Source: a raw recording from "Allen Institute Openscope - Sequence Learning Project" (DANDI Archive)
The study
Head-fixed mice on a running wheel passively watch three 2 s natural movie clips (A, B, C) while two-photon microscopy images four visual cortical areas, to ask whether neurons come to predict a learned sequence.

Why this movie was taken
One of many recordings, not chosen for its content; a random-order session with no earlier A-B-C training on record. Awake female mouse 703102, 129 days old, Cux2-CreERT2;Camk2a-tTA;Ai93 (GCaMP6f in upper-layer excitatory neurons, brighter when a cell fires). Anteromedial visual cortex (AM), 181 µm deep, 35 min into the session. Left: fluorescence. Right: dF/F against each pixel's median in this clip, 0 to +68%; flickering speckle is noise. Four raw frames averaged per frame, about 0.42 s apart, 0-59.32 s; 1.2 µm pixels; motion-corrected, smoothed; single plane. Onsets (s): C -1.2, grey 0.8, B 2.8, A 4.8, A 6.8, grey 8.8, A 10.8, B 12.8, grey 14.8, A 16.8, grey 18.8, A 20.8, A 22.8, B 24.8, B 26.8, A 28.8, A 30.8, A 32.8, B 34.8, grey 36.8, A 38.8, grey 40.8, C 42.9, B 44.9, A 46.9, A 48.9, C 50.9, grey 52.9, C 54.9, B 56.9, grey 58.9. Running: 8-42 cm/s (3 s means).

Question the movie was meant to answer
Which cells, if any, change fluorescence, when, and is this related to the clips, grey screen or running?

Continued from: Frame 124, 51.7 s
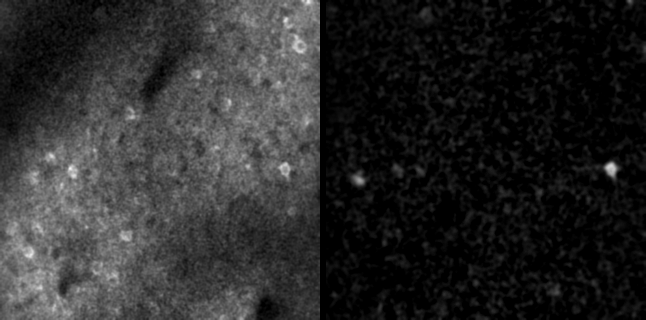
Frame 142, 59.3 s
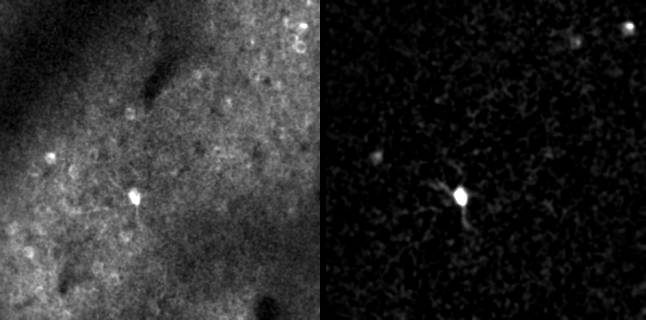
AM ends by confirming a relay in clip C. In both of these Cs the side-edge soma fires first (51.7-52.2 and 56.0 s), the opposite-edge soma follows 1.3-1.5 s into C (52.2-52.6 and 56.4 s), and the lower neuron bursts as C ends (53.0 and 56.8-57.2 s), once before grey and once before B. All three have now taken part in four Cs, counting the first, which was already under way at 0.0 s. That makes C responses as well supported as those to A and B.

The final B brings back its early neuron at 57.2 s, the upper-edge cell at 58.1-58.5 s and the mid-field ring cell at 58.9 s, each at its usual phase and now in seven Bs of seven.

Grey also has its own cells. The branching mid-field neuron bursts at 53.0-53.4 s, after C, and at 59.3 s, after B, as it did after B at 37.0 s. The upper-edge grey-onset neuron fires with it, more weakly the first time. The paired spots reappear from 53.4 s at the same place as in four earlier greys, probably dendrites of an out-of-plane cell. The long-dendrite neuron fires at 54.3 s, this time after C.

With only 3 s running means, locomotion can still scale these responses, but stimulus timing explains them best.

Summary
Upper-layer excitatory neurons of AM work here as a sparse population whose members take turns. A cell fires a burst, calcium enters and GCaMP6f brightens its soma and sometimes its dendrites, then calcium is cleared within about a second. Typically about three spots are active at once, but many are the same cells returning at the same moment of the same stimulus. In B an early soma (all seven Bs) is followed by an upper-edge soma and then a mid-field one. In A a lower soma fires 1.1-1.4 s after onset and a cell beside the small lower vessel at the end. In C a side-edge, an opposite-edge and a lower soma fire in turn. Grey has its own cells. Thin dendrites fade before their soma (10.1-10.5 s), probably because they clear back-propagated calcium faster. The field-wide rise and fall in each clip is equal over the vessel shadow and appears in the same mouse standing still and in another area, so it is screen light rather than firing or movement.

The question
Yes for the stimuli, only partly for running. In a test shuffling stimulus order, 36 of 73 active spots (some are parts of one cell) follow stimulus and phase at a 5% false discovery rate. The early-B soma fires at 2.9-3.4, 13.0, 25.2, 26.9-27.3, 35.3, 45.0 and 57.2 s; the upper-edge cell peaks at 3.8-4.2, 14.3, 26.1, 28.2-28.6 and 58.1 s, weakly at 36.2 and 46.3 s. The late-A cell fires strongly in 10 of 12 As. The opposite-edge C soma fires in all four Cs (0.4, 44.2, 52.2, 56.4 s), and an upper-edge grey cell 0.2-0.5 s into six of eight greys. Running has only 3 s means: active spots were most numerous when it was slowest (8 cm/s, 27-30 s), with a rank correlation of -0.51 across 20 bins. Without that bin, when the plane also shifted slightly, it is -0.42 and not significant. Net suppression by running is known in AM (PMC8967903), but this minute cannot establish it. Nothing here tests sequence prediction.

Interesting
1. B is marked by a three-cell relay, early, mid-to-late and end, in all seven Bs. The early cell fires whether grey, A, B or C came before, so it needs no particular predecessor. High confidence in the recurrence; the visual feature is unknown. Show still frames or reversed clips.

2. The late-A neuron is nearly all-or-none. Its bursts shorten across three consecutive As (29.9-34.5 s) and it nearly fails in the second A of a later pair, but it was silent in the A at 20.8 s, after grey, and strong in the next. Simple adaptation therefore fits poorly. Moderate confidence; vary gaps between As while tracking running and pupil.

3. Grey cells may remember the preceding clip. A mid-field neuron with branching dendrites fires after B (15.1 weakly, 37.0, 59.3 s) and after C once (53.0 s), in none of three greys after A. An edge neuron with long dendrites is strong after A twice (10.1, 19.8 s) and absent after B. Offset responses or afterimages could do this. Low to moderate confidence with eight greys; compare many greys after each clip.

